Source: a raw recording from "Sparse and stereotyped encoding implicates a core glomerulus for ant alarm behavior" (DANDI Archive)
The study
The authors image the antennal lobe, the brain's first smell centre, in living clonal raider ants (Ooceraea biroi) given alarm pheromones, general odorants or paraffin oil (control). They ask how alarm pheromones are represented across glomeruli and how alike this is between individuals.

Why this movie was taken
It is one of many recordings, from the unilateral alarm pheromone series; nobody chose it for what it shows. The worker, 91-98 days into adulthood, received 12% 4-methyl-3-heptanol from 2.3 to 7.3 s. GCaMP6s in olfactory sensory neuron axons brightens as calcium rises. Right lobe; up is lateral, right anterior, though the picture may be rotated or mirrored. Left: fluorescence, dim planes brightened. Right: largest dF/F among planes against the first two volumes, black 0% or less to white +181%; falls are not shown, and movement or depth drift can cause speckle, patches or bright edges. Maximum projection of 8 of 33 planes (35-140 µm deep, 15 µm apart), so depth is lost. Sideways shifts were corrected per plane, bleaching was not. 40 volumes, about 1.2 s apart, 0-47.18 s; 0.385 µm per pixel.

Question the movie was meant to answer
Does fluorescence in the antennal lobe change around the odour pulse, and if so where, when and for how long?

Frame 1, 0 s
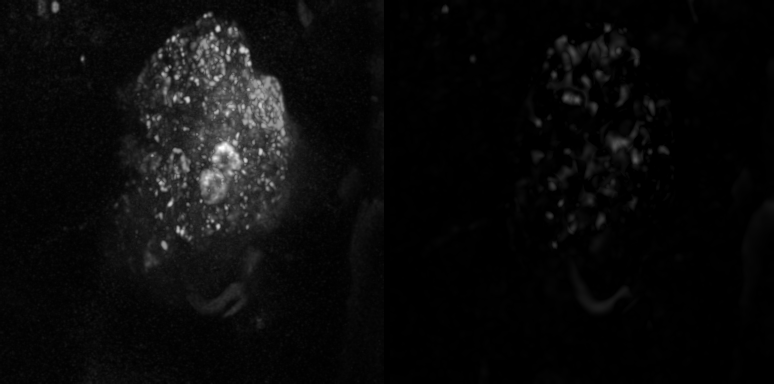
The antennal lobe is the ant's first smell centre, where olfactory sensory neurons from the antenna end in rounded knots of neuropil called glomeruli. In insects generally, neurons sharing an odorant receptor converge on the same glomerulus, so an odour's identity becomes a spatial pattern; clonal raider ants have roughly 500 glomeruli. Odour binding opens receptor channels in the antenna, spikes travel down the axons, and calcium enters the terminals to trigger transmitter release. GCaMP6s reports that calcium, so this is the lobe's sensory input; the projection neurons and local interneurons that read and shape it are unlabelled. The experiment asks which glomeruli 4-methyl-3-heptanol, an alarm pheromone, recruits.

The odour is still 2.3 s away, so the lobe is at rest. The axons give it a granular baseline glow, with two rounded, bright glomeruli near its middle and coarser textured ones toward its lateral and anterior edges. That brightness could reflect dense innervation, strong expression or high resting calcium, and does not itself mean activity. The small puncta are probably axon terminals or varicosities, though some could be autofluorescent. The dF/F map has only faint, scattered patches; because this volume is half of its own baseline, they probably reflect noise or slight tissue movement, with no glomerulus clearly active.

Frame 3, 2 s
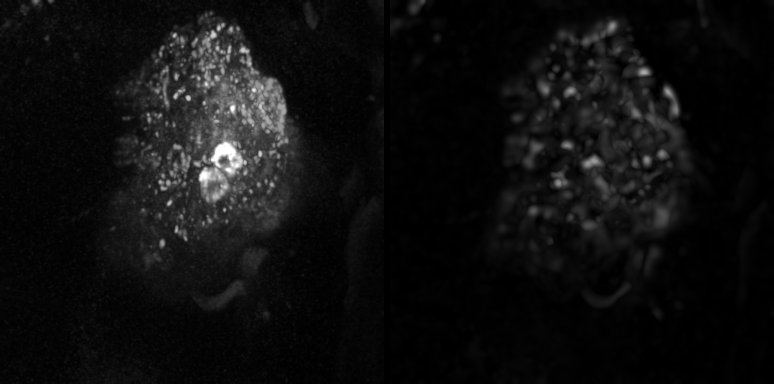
The odour valve has only just opened: at about 1.2 s per volume this one is probably scanned from about 2.4 to 3.6 s, so its last planes reach some 1.3 s into the pulse. Odorant still has to reach the antenna, and GCaMP6s takes time to brighten; a related study of this species still counted about the first second of odour as baseline [PMC11265976]. Any response would be only beginning.

The two central glomeruli look brighter than at 0 s, most clearly the upper one, but the larger part of its rise had come at 1 s, before the odour. Puncta also rearranged between 0 and 1 s, and again between 1 and 2 s, so movement before the pulse was as large as movement at its onset. Because the first two volumes form the baseline and differ from each other, the dF/F that now covers the lobe, with edge crescents and a soft patch near the anteromedial margin, probably owes most to tissue position. Early calcium entry into the central glomeruli remains possible, but needs a rise that persists once the lobe settles.

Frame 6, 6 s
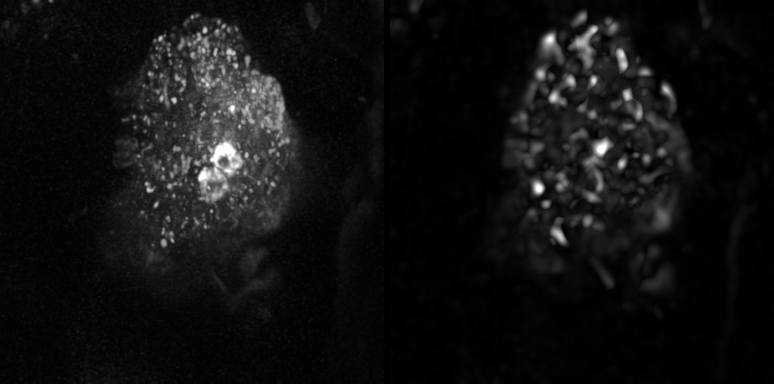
Through most of the odour pulse the sensory axons show no clear glomerular calcium response. At 4 and 5 s, up to about 2.5 s after valve opening, dF/F is no stronger than at onset. The central glomeruli stay bright without a matching dF/F rise inside them, so the sign of early calcium entry raised at 2 s has not strengthened. One soft, roughly glomerulus-sized area near the anteromedial margin is raised at 2 and 4 s, almost gone at 5 s and back at 6 s. Terminals would hardly switch calcium this way between volumes, so tissue passing through focus is more likely.

At 6 s, dF/F jumps within one volume, in fragments beside the upper central glomerulus, toward the posterior side and at the lateral tip. A whole layer of puncta has stepped about 5 µm toward the posterior side, while the central and anterior glomeruli stay within about half a micrometre. Neighbouring tissue could hardly shear that far so abruptly, so one imaging plane has probably been aligned differently; a real slip of that layer is less likely. Either way, the fragments mark displaced puncta rather than calcium, and a weak response could be hidden among them.

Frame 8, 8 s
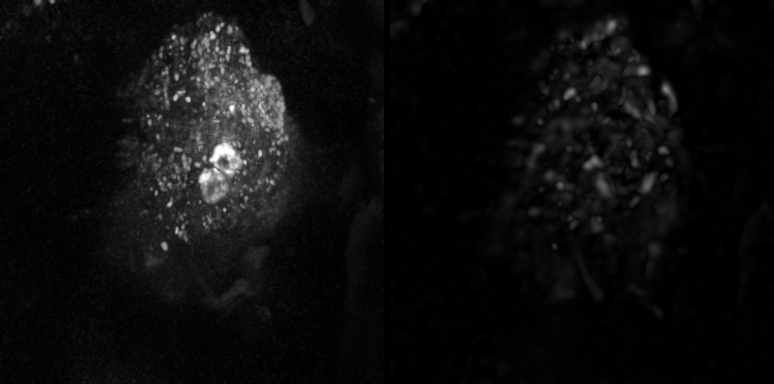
A small part of the lobe may now be responding to the odour. Toward the anterior side of the lower central glomerulus, an elongated patch about 5 µm across rises from about 14% dF/F at 5 s to 33% at 7 s and 50% in this volume, which starts about 1.2 s after the valve closed, while the tissue around it does not. Axon terminals recruited during the pulse could do this: a related study of this species measured peak responses from about 3.6 to 8.6 s after nominal odour onset [PMC11265976]. Movement is still a rival explanation, so the patch is worth following.

The fragments that jumped at 6 s behave quite differently. They hold their shapes at 7 s, then collapse together by 8 s, faster than GCaMP6s usually dims, as the layer of puncta steps back by the same 5 µm. Structures beyond the medial edge still change shape, so real tissue movement continues as well.

The upper central glomerulus is bright but its interior is dark in dF/F, so its brightness is mostly baseline. A modest patch overlies part of the lower one, and a crescent lingers on the anterior margin; weak calcium entry or leftover displacement could explain either.

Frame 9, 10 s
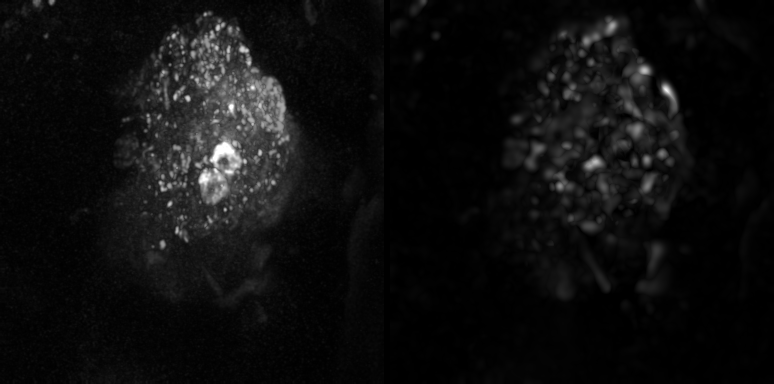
The small anterior patch keeps brightening, to about 59% dF/F about 2.4 s after the valve closed, which strengthens the case for odour-driven calcium in those terminals. It stayed in one place while the layer of puncta stepped away and back. The same site in a steadier recording of this ant at 3% odour also rose at about this time, which accidental movement would not readily repeat. A rise that continues past valve closure is plausible, since odorant clears slowly from the air line and GCaMP6s sums calcium over seconds.

Elsewhere dF/F also rises within about 1.2 s, but without the strong fragments of 6 and 7 s, because the layer of puncta has not moved again. The thin crescent along the anterior glomerulus strengthens most, as expected if that margin is offset against its dark surroundings, and the patch beside the junction of the central glomeruli strengthens too. The patch over the lower one barely changes. A rounded structure at the posterior margin, streaked at 8 s, is now resolved with a faint, broad rise; a shift in depth or in the lobe's position could explain this wider change.

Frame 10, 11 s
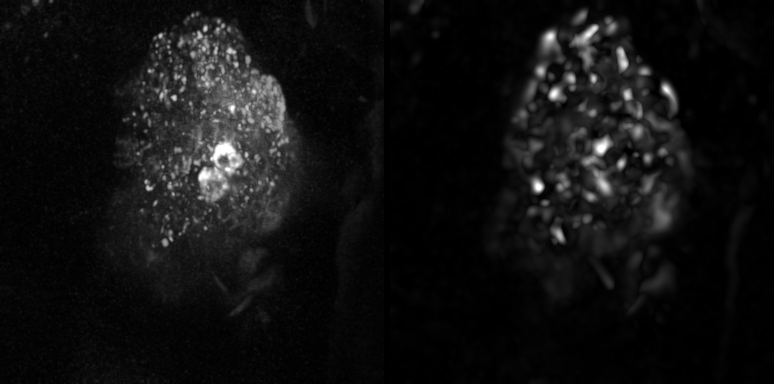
The likely response holds: the small anterior patch stays at about 60% dF/F about 3.6 s after the valve closed, hardly disturbed by the jump around it. Calcium in those terminals has therefore probably not yet begun to clear.

Across the rest of the lobe the strong fragments of 6 and 7 s return within one volume, almost unchanged in pattern, including the patch against the upper central glomerulus and the posterior spot. The layer of puncta has stepped about 5 µm toward the posterior side again, by the same amount as before, while the central and anterior glomeruli stay in place. A step that repeats this exactly, during and after odour, is probably mechanical or an alignment change. Bright rims on the posterolateral margin fit that layer's outline moving.

The elongated patch over the lower central glomerulus more than doubles without filling it; because it jumps with the layer, any calcium rise there is hard to separate. Toward the anteromedial side, the soft, roughly glomerulus-sized rise seen at 2, 4 and 6 s reappears, stronger than before. Such switching between volumes favours deeper neuropil moving through focus over delayed calcium entry.

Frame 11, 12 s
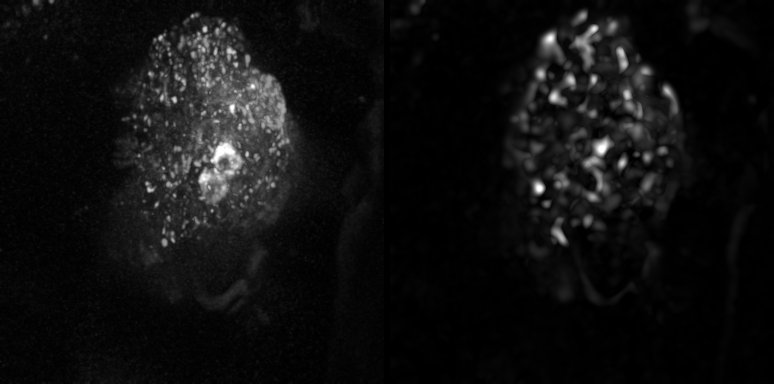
The broad anteromedial rise did not last: it has almost vanished by this volume, about 4.8 s after the valve closed, so the case for delayed calcium entry there is weak. The axons' fluorescence dims in the same area, and the structures beyond the medial edge change from short bars into a curved band at the same moment. GCaMP6s would usually fade more gradually, so tissue probably moved into focus at 11 s and out again.

The small anterior patch, by contrast, stays at about 57% dF/F, close to its peak. Its slow course, set against the anteromedial flicker, is what lingering calcium in odour-driven terminals would look like.

The strong patch against the upper central glomerulus and the posterior spot keep their shape and strength because the layer of puncta stays in its stepped position. That persistence does not indicate calcium, since these pieces follow puncta. The anterior crescent weakens by about a third, so its margin still moves separately. Over the lower central glomerulus, the elongated patch narrows to a curved sliver, unlike a response filling its terminals.

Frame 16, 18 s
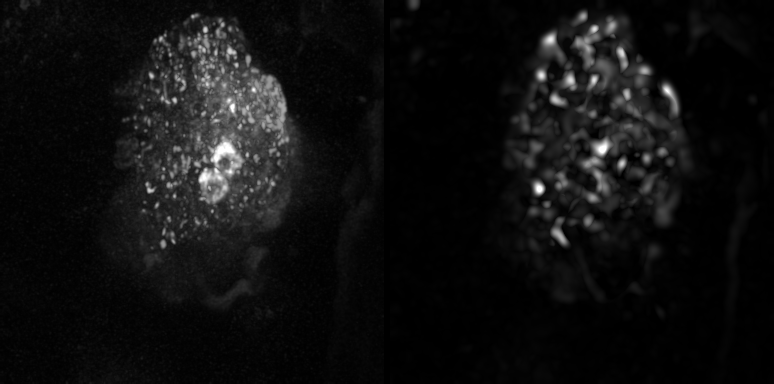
Calcium in the small anterior patch is probably beginning to clear: it falls from about 60% dF/F at 10 to 11 s to about 46% now, nearly 11 s after the valve closed. So slow a decline fits terminals that took up calcium during the pulse, though drift and bleaching may contribute a little.

The strong fragments do not decline in this way. The patch against the upper central glomerulus and the posterior spot keep their shape and nearly their strength throughout, as the layer of puncta stays about 5 µm from its baseline place. A lasting offset explains them better than calcium. The anterior crescent instead rises and falls nearly twofold, so that margin moves on its own.

The medial side keeps moving. The soft anteromedial rise strengthens by 15 s, weakens at 16 and 17 s and partly returns at 18 s, roughly as the structures beyond that edge switch between straight bars and a curved band. This supports the earlier reading that tissue moves in and out of focus there. The patch over the lower central glomerulus also narrows and widens without filling it. Recurrent muscle contraction or fluid pumping is a possible cause, but sampling every 1.2 s is too coarse to establish a rhythm.

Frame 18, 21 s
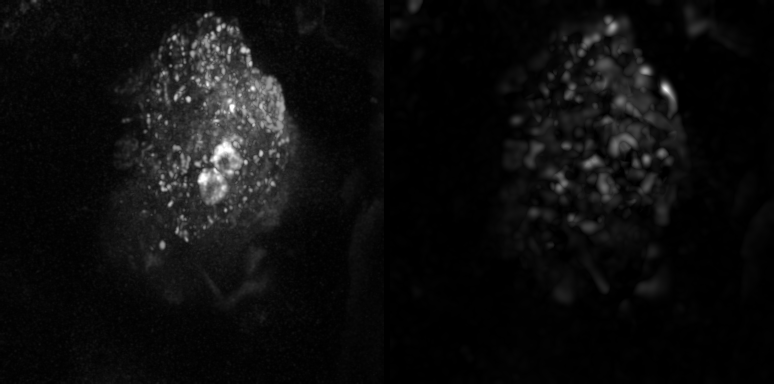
The layer of puncta steps back to its baseline place, and the strong fragments that had lasted since 11 s collapse with it. At 19 s the patch against the upper central glomerulus, the posterior spot and the lateral fragments are nearly unchanged; by the next volume, about 13 s after the valve closed, they have mostly gone. Separate axon terminals would hardly clear calcium together within 1.2 s, so these pieces did not report sustained calcium. The 8 s collapse was the same step.

The small anterior patch survives this collapse, at about 39% dF/F against 40% at 19 s. It therefore does not depend on the layer's position, and its gradual fall from about 60% remains consistent with odour-driven calcium clearing.

The anterior crescent also persists, as it did at 8 s, so that margin is still offset. A modest arc now follows the rim of the upper central glomerulus, and a patch covers part of the lower one. Calcium in peripheral terminals could produce such an arc, but its appearance during the step favours a small offset in depth or position.

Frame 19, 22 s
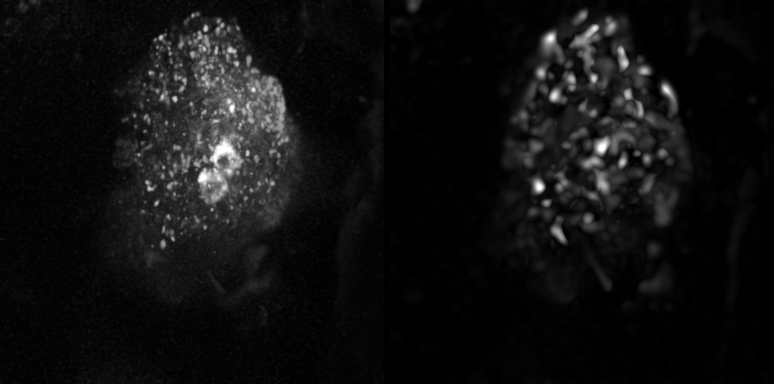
The layer of puncta steps posteriorly again only one volume after returning, and dF/F jumps with it about 14.5 s after the valve closed. The 11 to 19 s pattern reappears: the strong patch against the upper central glomerulus, the posterior spot, the lateral fragments and a faint posterolateral rim. Axon terminals in many glomeruli would be unlikely to lose and regain calcium together this fast, in the same fragments, long after the pulse. The central glomeruli stay in place, so the whole lobe has not slipped; one layer has moved or been aligned differently.

The small anterior patch is still clear, at about 50% dF/F, up slightly from 21 s. The small rise probably reflects the movement around it, and the patch remains below its peak at 10 to 11 s.

The anterior crescent changes little, so that margin apparently stays offset in both positions. The arc on the upper central glomerulus persists but is dimmer, and the patch over the lower one becomes an irregular fragment. Neither fills its glomerulus.

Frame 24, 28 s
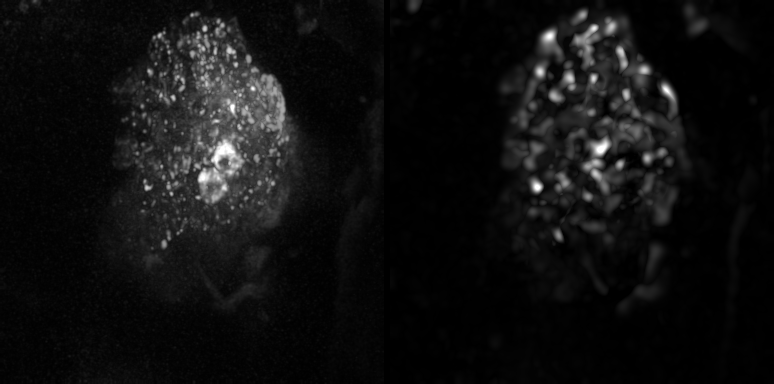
The small anterior patch continues its slow decline, to about 42% dF/F about 20 s after the valve closed, so calcium is probably still clearing from those terminals. Elsewhere the axons show no clear odour-locked change. The layer of puncta stays in its stepped position, and the patch against the upper central glomerulus and the posterior spot keep nearly the same shape and strength. The anterior crescent strengthens by about half between 24 and 25 s, so its margin shifts separately. A smaller spot near the medial border shrinks by 28 s, probably through slow drift or the moving medial tissue. The patch over the lower central glomerulus still narrows and widens without filling it.

The anteromedial rise peaks at 23 s, is nearly gone one volume later, and partly returns at 28 s. Such brief, irregular rises, far from the pulse, fit tissue passing through focus better than a sustained response, though spontaneous calcium entry cannot be excluded. The structures beyond the medial edge also keep changing, but the alternation suggested at 18 s is not strict: the rise is strong beside a curved bar at 23 s and weak beside straight bars at 25 s. Several tissue motions may therefore be combining.

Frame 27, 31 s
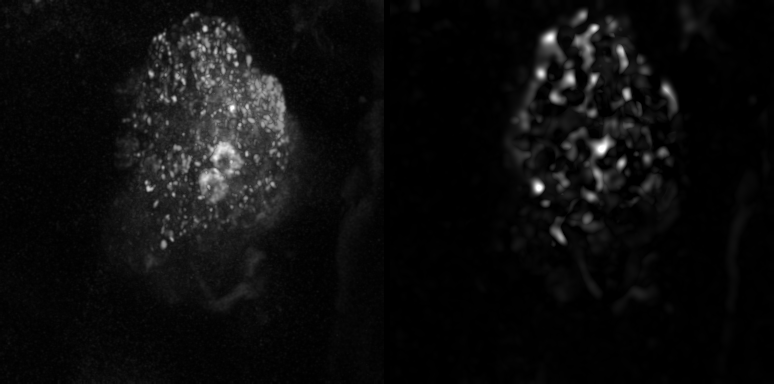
The layer of puncta keeps its stepped position, but by 31 s, about 24 s after the valve closed, the softer signal between the strong fragments fades. The patch against the upper central glomerulus and the posterior spot persist, while diffuse dF/F falls on both the posterior and anterior sides and the two central glomeruli dim. Most of this happens within one volume, faster than bleaching would be expected to act. Falling calcium or reduced spontaneous firing is possible, but the medial tissue changes shape at the same time, so a small depth shift is more likely.

The small anterior patch does not join this sudden drop. It stands at about 34% dF/F, continuing its slow decline, as expected of calcium clearing locally rather than of the wider focus change.

The anteromedial rise weakens at 29 s, returns slightly at 30 s and nearly disappears at 31 s. The spot near the medial border does the reverse, enlarging at 29 and 31 s. Such opposite changes fit tissue rocking through focus, so the slow drift offered at 28 s for that spot's shrinkage now looks unlikely.

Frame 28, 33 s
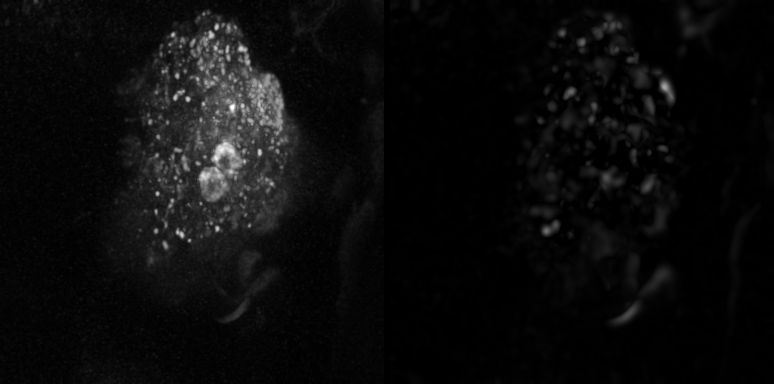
The small anterior patch outlasts another collapse. About 25 s after the valve closed nearly all other dF/F drops within one volume, yet the patch holds at about 34%, unchanged from 31 s. A local rise that survives when its surroundings fall is better explained by slowly clearing calcium in those terminals than by the lobe's position.

The layer of puncta has returned to its baseline place for a third time, so the patch against the upper central glomerulus, the posterior spot and the lateral fragments largely vanish. The softer signal falls as well, so other layers have probably also come nearer their baseline position and depth than at 8 or 21 s. The central glomeruli do not brighten as this happens; the lower one dims slightly and the upper one's interior becomes dark in dF/F. A modest patch again covers part of the lower one, and a small offset or a weak local calcium rise could explain it.

The anterior crescent persists, and beyond the medial edge a curved band now brightens in dF/F, so the return is incomplete and the medial tissue is still moving.

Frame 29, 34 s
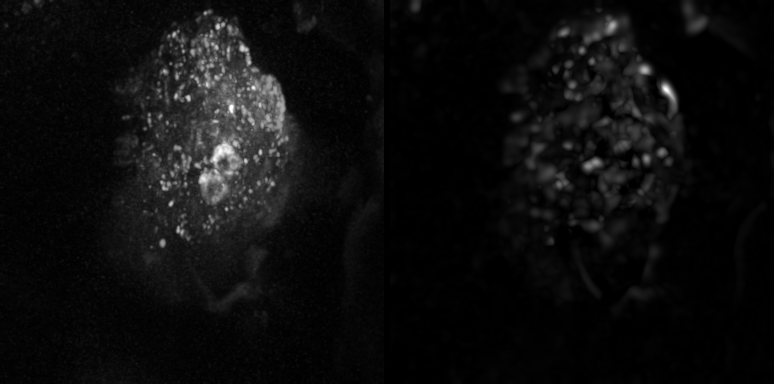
The layer of puncta stays at its baseline place, but softer dF/F returns across the lobe about 27 s after the valve closed. The pattern closely matches those of 10 and 21 s: the patch beside the junction of the central glomeruli reappears, while the strong patch against the upper one does not. Axon terminals across many glomeruli would hardly regain calcium in this familiar pattern within one volume, so tissue position is again more likely than a delayed odour response.

The small anterior patch moves the other way, easing to about 28% dF/F, about half its value at 10 to 11 s. That gradual fall, while most signal rises, supports calcium still clearing there.

The anterior crescent lengthens and the separate spot just lateral to it, faint at 33 s, brightens again. Beyond the medial edge, the curved band gives way to thin, angled bars, so the medial tissue is moving too. The upper glomerulus's interior stays mostly dark in dF/F. The patch over the lower one becomes an elongated fragment of similar strength, leaving weak calcium entry there undecided.

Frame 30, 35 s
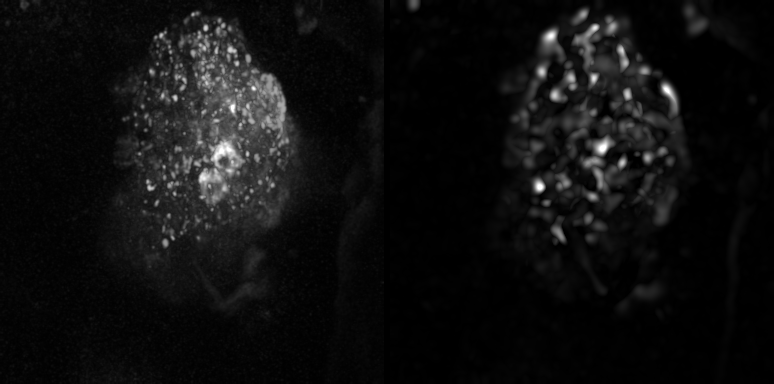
The layer of puncta steps posteriorly again about 28 s after the valve closed, bringing back the familiar bright patch against the upper central glomerulus, the posterior spot and a posterolateral rim. At 34 s only the softer signal and the patch beside the junction of the central glomeruli had returned. The same sequence occurred at 10 and 11 s, when odour had only recently ended, so its repetition supports a mechanical or alignment cause for the strong fragments.

Puncta near the lateral tip move about 5 µm posteriorly while the central glomeruli barely shift. This fits planes moving, or being aligned, by different amounts, and not rigid sliding of the lobe.

The small anterior patch ignores the step, staying at about 28% dF/F. Signal that depends on calcium should do so, which keeps this the best candidate for an odour response.

The upper glomerulus's dF/F looks ring-like, probably through a small offset because the dark centre in its fluorescence was present throughout. Only an elongated fragment crosses the lower one. A small, soft anteromedial rise returns, as it has during earlier movements.

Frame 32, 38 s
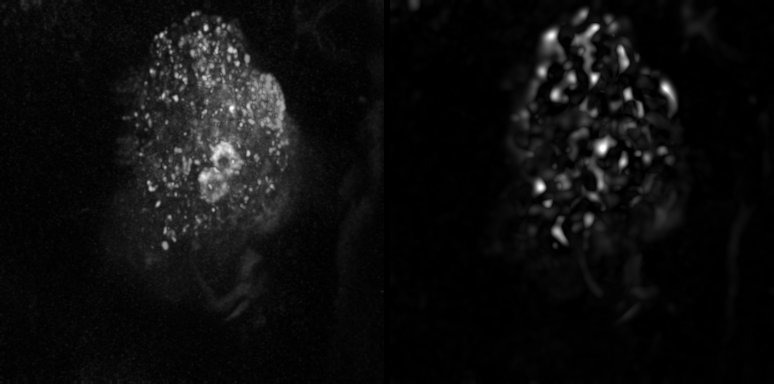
The layer of puncta keeps its stepped position while the lobe probably rocks slightly in depth, about 30 s after the valve closed. The patch against the upper central glomerulus and the posterior spot hold nearly steady, and the anterior crescent weakens by about a fifth. The softer signal between them is strong at 36 s, then drops across the anterior and posterior sides within one volume.

The anteromedial rise follows the same course, brightening at 36 s and fading by 38 s, while the spot near the medial border enlarges. This combination also appeared at 31 s, and its return supports tissue passing through focus over falling calcium. Structures beyond the medial edge change from angled bars to a curved band at the same moment, and a faint structure outside the anterolateral margin becomes branched, so movement extends beyond the lobe.

The small anterior patch changes little, at about 26% dF/F, its slow decline continuing beneath these faster swings. Over the lower central glomerulus, dF/F narrows to a curved strand beside a dark interior, unlike a response filling its terminals.

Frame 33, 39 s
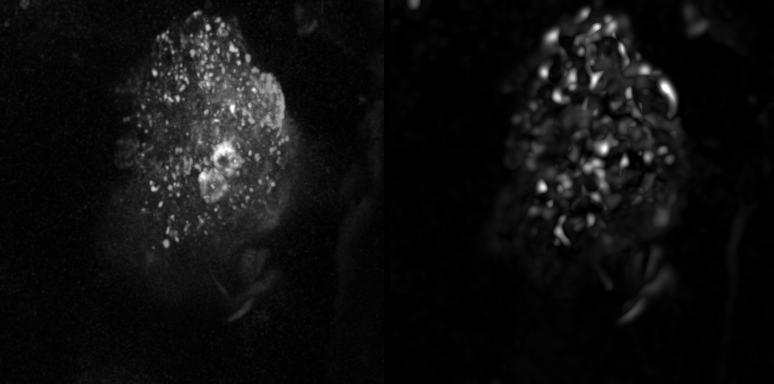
The layer of puncta moves part of the way back toward its baseline place, about 31 s after the valve closed. Its offset shrinks from about 5 to 4 µm, and the fragments that depend on it weaken: the patch against the upper central glomerulus by about a sixth and the posterior spot by about a third. The softer dF/F between them recovers on both the anterior and posterior sides within one volume, so tissue passing back through focus explains it better than renewed firing, though spontaneous calcium entry is not excluded.

The small anterior patch stays near 29% dF/F, so the likely odour response has not been renewed either.

The anterior crescent strengthens and the separate spot just lateral to it reappears, as at 34 s, so that margin probably shifts too. Tissue outside the lobe moves at the same moment, with the medial curved band becoming angled bars and the branched anterolateral structure becoming compact. Over the lower central glomerulus, the strand breaks into a lumpy chain that still leaves part of its interior dark, so its terminals are not responding as a unit.

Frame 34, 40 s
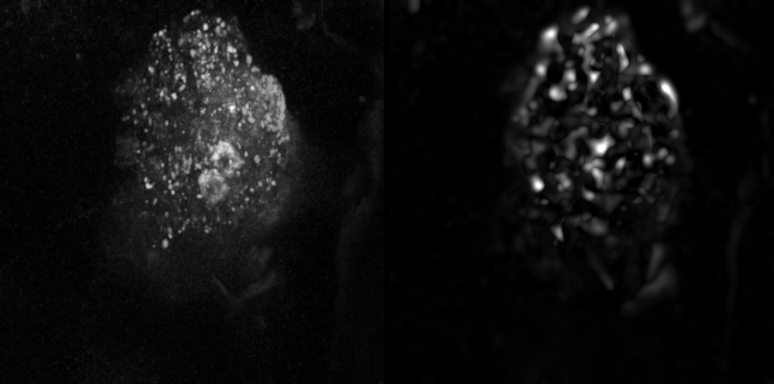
The layer of puncta returns to its full offset of about 5 µm, and its fragments strengthen again about 33 s after the valve closed. The patch against the upper central glomerulus enlarges, the posterior spot recovers and the posterolateral rim brightens into a long strip, as expected if that layer's outline moves with them.

The anteromedial rise fades and both central glomeruli dim, while softer dF/F thins mainly on the anterior side. This partly repeats 31 and 38 s, but the spot near the medial border now shrinks where it had enlarged, so these swings do not follow one fixed sequence. Several tissue movements are probably combining. Outside the lobe, the medial bar widens into a wedge and the anterolateral structure lengthens, so surrounding tissue is moving too.

The small anterior patch is down to about 24% dF/F, less than half its peak, consistent with calcium still clearing. The lumpy chain over the lower central glomerulus breaks into separate pieces, again without filling it.

